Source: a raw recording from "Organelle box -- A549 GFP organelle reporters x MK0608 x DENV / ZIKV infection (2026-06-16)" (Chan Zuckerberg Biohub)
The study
Live A549 human lung adenocarcinoma cells carry a GFP organelle marker and an mCherry virus reporter. They are filmed uninfected or infected, with DMSO (vehicle) or MK-0608, a chemical inhibitor that blocks viral genome replication.

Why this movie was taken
It is one of 16 fields of well D1 (dengue virus plus 30 uM MK-0608), to compare with the infected DMSO well and two uninfected wells; fields may overlap and are not independent replicates. Top left: GFP-SEC61B, marking endoplasmic reticulum (maximum projection, which may not span the cells' whole depth). Top right: label-free phase, one plane. Bottom left: mCherry pAL40, a DENV infection sensor; from general knowledge, not the record, such sensors sit in the endoplasmic reticulum and move into the nucleus once the viral protease cuts them. Bottom right: merge, GFP green, mCherry magenta. Spinning-disk confocal, 0.353 µm per pixel. Four frames, at 0, 6, 12 and 18 h after the first; filming began a few hours after virus was added, dose not given. Cells can move, divide or detach unseen between frames. Gamma is 0.7, the brightest parts can saturate, and bleaching, drift and focus are uncorrected.

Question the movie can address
With MK-0608 present, do the sensor's location and brightness, the endoplasmic reticulum or the cells change over 18 h, and in which cells?

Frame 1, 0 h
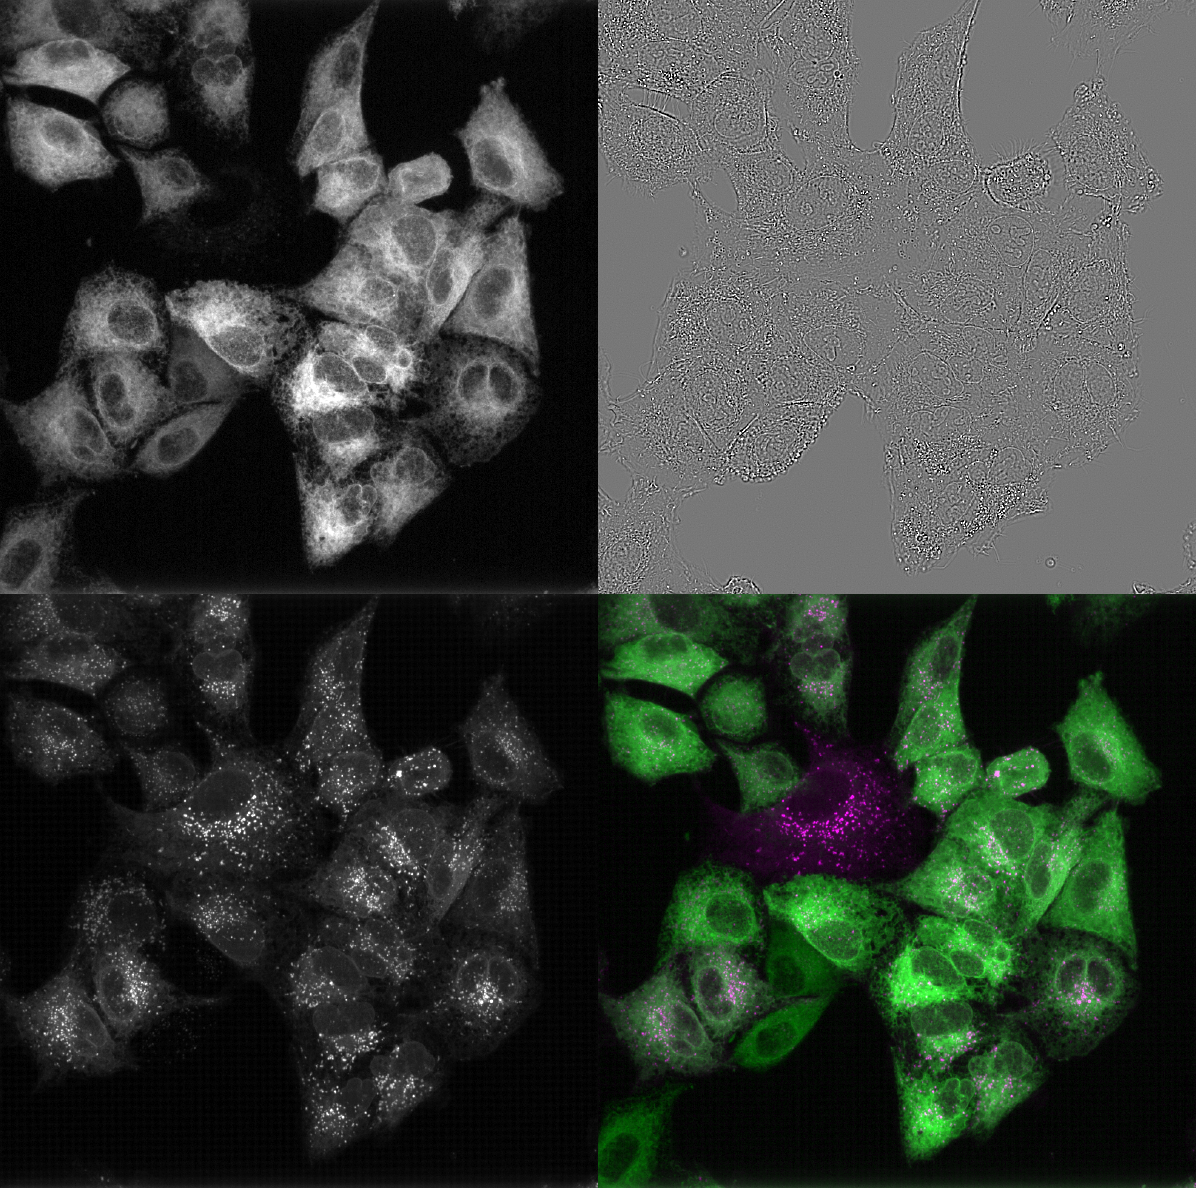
These A549 lung epithelial cells report on dengue infection through their endoplasmic reticulum (ER), where the virus translates its polyprotein and, in other work, remodels membranes into replication sites. SEC61B, a translocon subunit, marks that ER. The pAL40 sensor is expected to release mCherry to the nucleus once the viral NS2B-NS3 protease cuts it. MK-0608, an adenosine analogue, blocks the viral polymerase; incoming genomes can still be translated, but without new RNA copies the protease should stay scarce. The test is whether nuclei gain sensor over 18 h.

A few hours after virus addition, the ER looks intact: it forms a lacy periphery, denser around the nuclei, and continuous nuclear envelopes. Its brightness varies between cells, probably through unequal expression. One large, spread cell has almost no SEC61B but abundant sensor, while a few cells at lower left have SEC61B and almost no sensor, so they cannot report infection.

Most sensor sits in juxtanuclear puncta over a faint cytoplasmic background. These puncta are probably lysosomes or related compartments, where mCherry resists degradation, rather than viral structures. The large cell's nucleus is dark; several clustered nuclei show a faint haze, but no nucleus is strongly filled. There is thus no clear sign of sensor cleavage, though this cannot show which cells took up virus.

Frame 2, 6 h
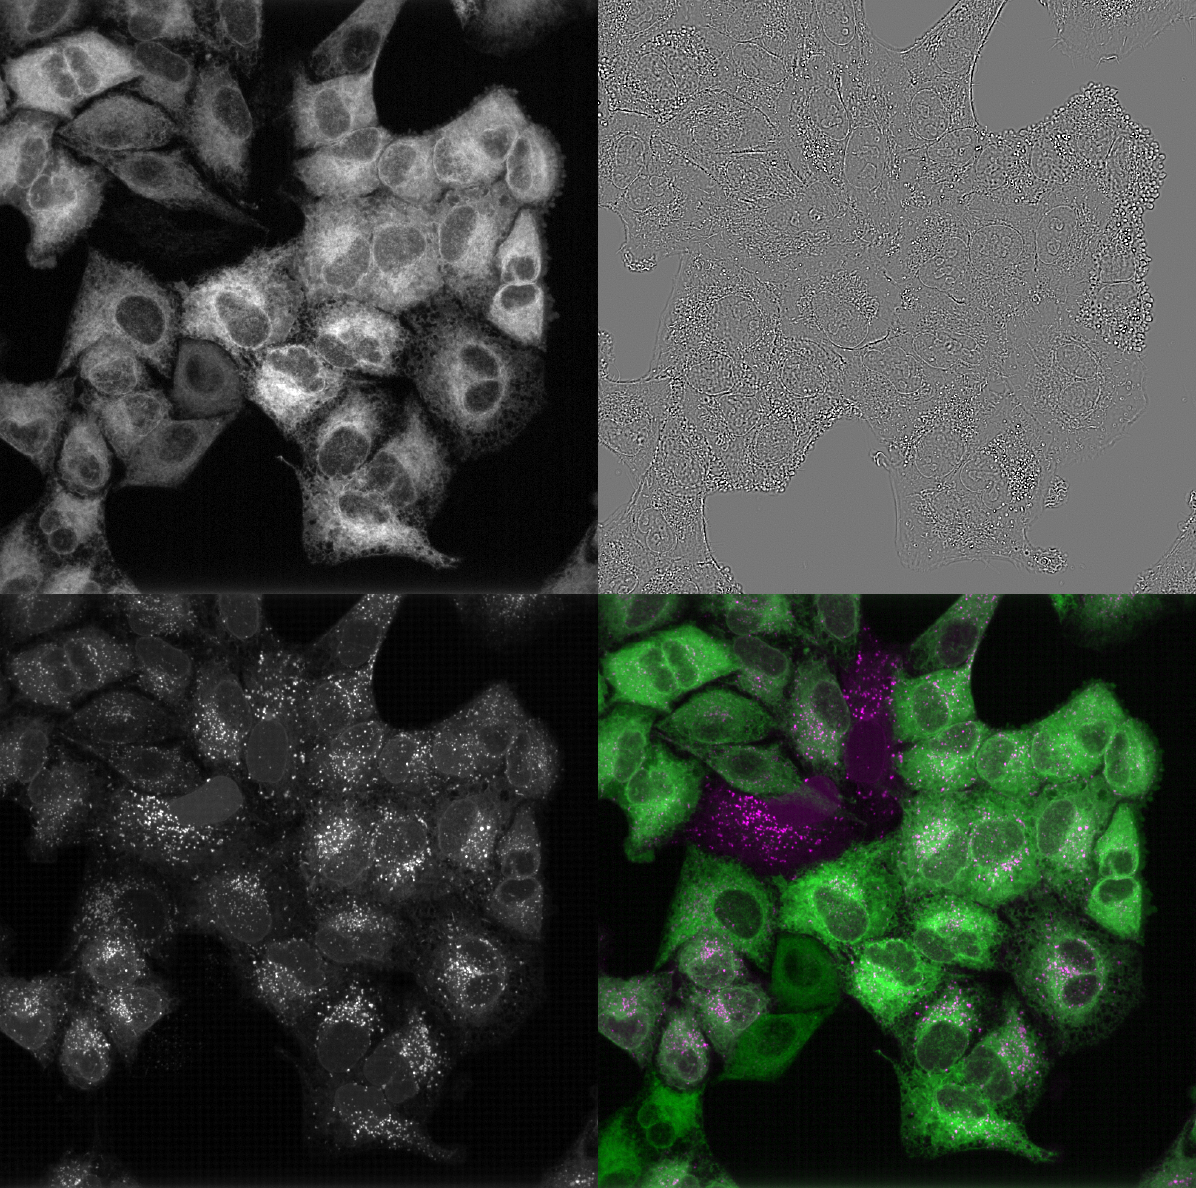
The clearest candidate for sensor activation is now the lineage with almost no SEC61B. Where one large cell had a dark nucleus, two neighbouring cells now share its low-SEC61B, sensor-rich signature, so it probably divided unseen. Both nuclei hold an even mCherry signal, but only the left one clearly exceeds its cytoplasm, about twofold; the other merely matches it, as many nuclei do in uninfected wells. The puncta persist. Viral protease, made from incoming genomes or from replication that escaped MK-0608, probably freed the sensor in the left cell. Cytosolic mCherry entering during mitosis is less likely, because cells divide in the uninfected wells without such filling. If the two are sisters, they count as one lineage.

Most other cells keep their sensor in juxtanuclear puncta without comparable nuclear filling, whereas several nuclei are already evenly filled at this time in an infected field without drug. That fits MK-0608 limiting protease, though one field per well is a thin comparison. The two sensor-positive cells at lower left appear to have become four, so proliferation continues. The ER remains lacy with continuous nuclear envelopes. Cells at the right margin now carry coarse blebs or vesicles in phase, possibly from stress or recent division, but their nuclear envelopes look intact.

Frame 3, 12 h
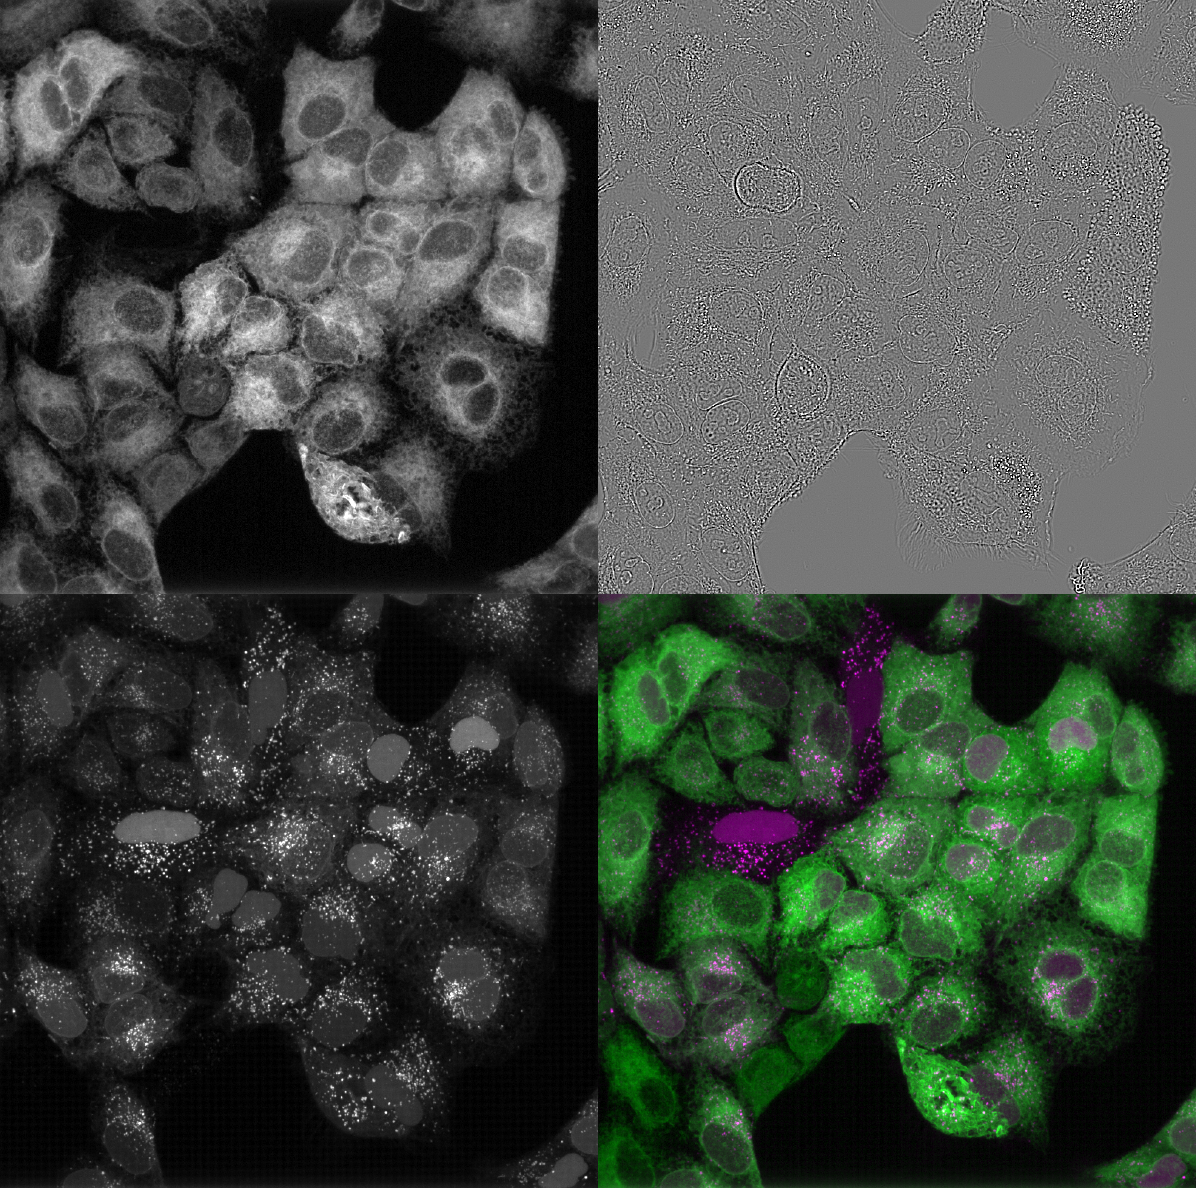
Freed sensor is now accumulating in the nuclei of many cells, so activation is no longer confined to the low-SEC61B lineage. That pair's nuclei now stand out from their cytoplasm, about fivefold in one and twofold in the other, and several SEC61B-positive cells at upper right and centre have joined them. The drug is therefore not holding protease down everywhere. Mitotic entry of mCherry cannot explain the large binucleate cell at right: its nuclei were no brighter than cytoplasm at 6 h and are now about twice as bright without an evident division. Uninfected wells, with or without MK-0608, show no comparable filling, so baseline cleavage is unlikely and viral protease is the best explanation, perhaps from replication escaping the drug. Many nuclei remain dim here, while most are filled at this time in an infected field without drug, so MK-0608 seems to delay the response. Juxtanuclear puncta persist.

Most ER stays lacy. One lower cell has contracted, its SEC61B gathered into dense, coarse strands around dark gaps. It is probably entering or passing through division rather than dying: retraction fibres still anchor it, its sensor is spread through the cell body, and cells in an uninfected well take on a similar look. Two other cells, one beside the low-SEC61B pair and one of the low-sensor cells, have rounded up, probably also for mitosis.

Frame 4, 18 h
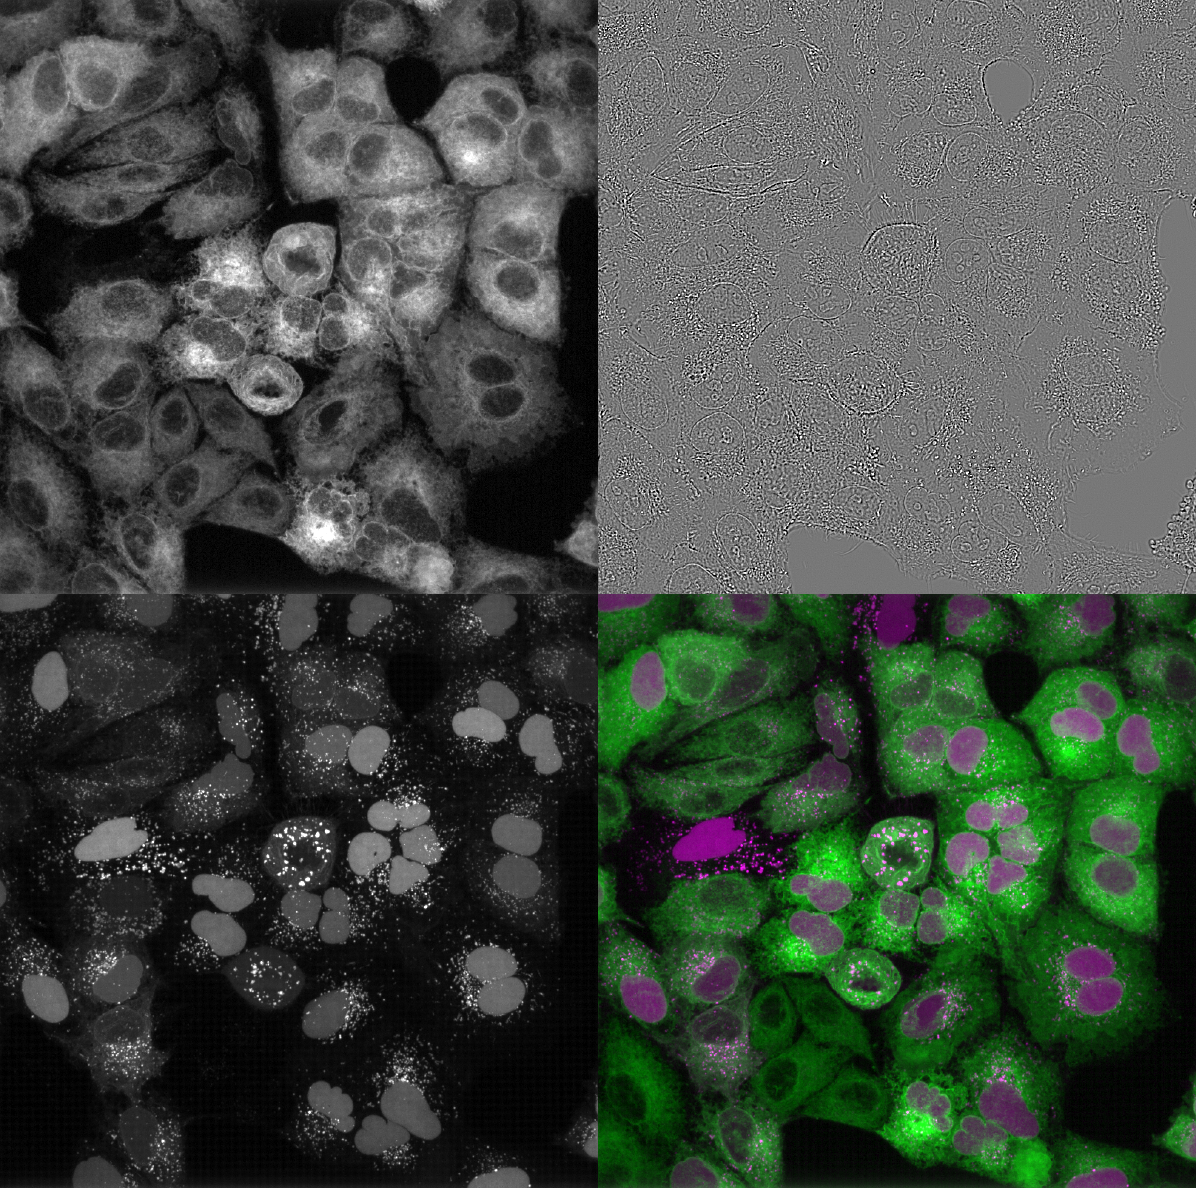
Freed sensor is now nuclear in most cells that express it, and these nuclei have brightened since 12 h. The right-hand binucleate cell's nuclei have roughly doubled again and the pair above it fills further, without evident division, while the reticular sensor haze around filled nuclei falls away. Cleavage is thus moving the ER pool into the nucleus and sparing the puncta. Viral protease is the best explanation, because uninfected wells keep their haze and unfilled nuclei for the full 18 h, with or without the drug. A protease-cut, ER-anchored reporter behaved alike in other work, entering nuclei in dengue-infected but not mock cells (PMC9640912). Infection has therefore escaped or outlasted MK-0608 here, with filled nuclei nearly as prominent as in an infected field without drug. The response stays uneven: some sensor-bearing nuclei at left, upper left and upper centre remain dim, and the low-sensor cells at lower left cannot report.

The population still proliferates. Two rounded central cells are probably in mitosis, with ER wrapped around a dark core, sensor puncta scattered and mCherry haze through the cell body, as expected if freed sensor spreads once the nuclear envelope opens. Lobed or clustered nuclei nearby may reflect faulty division, but such nuclei also occur in uninfected wells. Interphase ER shows no general collapse, and lacks the compact juxtanuclear SEC61B masses that many cells of the infected, untreated field now carry.

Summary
Dengue translates its polyprotein at the endoplasmic reticulum (ER), and its protease should cut pAL40 so that mCherry enters the nucleus. MK-0608 should keep protease scarce by blocking genome copying. At 0 h, these A549 cells had lacy ER, sensor mainly in juxtanuclear puncta and no strongly filled nucleus. By 6 h, one of a probable sister pair with almost no SEC61B had a clearly sensor-enriched nucleus. By 12 h, its sister and many SEC61B-positive cells had joined it, including a binucleate cell with no evident division. By 18 h, most sensor-expressing cells had brighter nuclei and less reticular sensor, while several at left, upper left and upper centre stayed dim. Puncta persisted throughout. Uninfected fields with and without the drug showed no such filling despite divisions, so cleavage by viral protease is the best explanation. The population grew more crowded, with probable mitoses at 12 and 18 h, and interphase ER kept its network and nuclear envelopes.

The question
Largely answered. Sensor location and nuclear brightness clearly change despite MK-0608: first in one low-SEC61B cell (6 h), then in many cells (12 h) and most sensor-expressing cells (18 h). Some cells remain dim, and those with little sensor cannot report. The change depends on infection, since it is absent from the uninfected fields compared. In an infected field without drug, several nuclei had filled by 6 h and most by 12 h; sensor-filled area at 12 h was about 10% of cell area there, against 4–6% in two drug-treated fields, but at 18 h it was similar (15% against 12–15%). The drug thus appears to delay rather than prevent protease activity. The ER shows local changes in dividing or lobed-nucleus cells, but not the widespread compact SEC61B masses of the untreated infected field. Cells proliferate without widespread death. These are single fields or neighbouring fields of one well, so the size of the delay is uncertain, and the movie cannot tell escaped replication from translation of incoming genomes. Per-cell nuclear-to-cytoplasmic ratios across wells, with viral RNA measured, are needed.

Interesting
1. The low-SEC61B, sensor-rich lineage responded first. High sensor expression may make cleavage easier to detect, or translocon-marker level may affect infection. Confidence is low: this is probably one lineage, and a large, puncta-rich cell with rather weak SEC61B in the untreated infected field still had a dark nucleus at 12 h, when most neighbours had filled. Sort cells by both reporters, infect them, and stain for NS3 and double-stranded RNA.

2. Cells with filled nuclei at 18 h have little cytoplasmic haze, whereas dim-nucleus cells at upper left retain it; puncta persist in both and in uninfected cells. Cleavage may drain the ER pool but spare a protease-inaccessible pool, perhaps lysosomal, where mCherry fluorescence is known to persist (PMC3931630). Confidence is high for the pattern, moderate for the cause. Use LysoTracker, a cleavage-site mutant and immunoblots.

3. Under MK-0608 the sensor is cut in most cells by 18 h, yet the ER mostly lacks the dense juxtanuclear masses seen without drug. In other work, perinuclear ER signal rose with nuclear reporter during dengue infection (PMC9640912). ER remodelling may need more viral product, or more time, than sensor cleavage does. Confidence is moderate for the difference, low for the cause. Follow treated cells longer and correlate both signals per cell. Lobed or multiple nuclei cannot serve as an infection sign here, as uninfected wells and 0 h cells have them too.

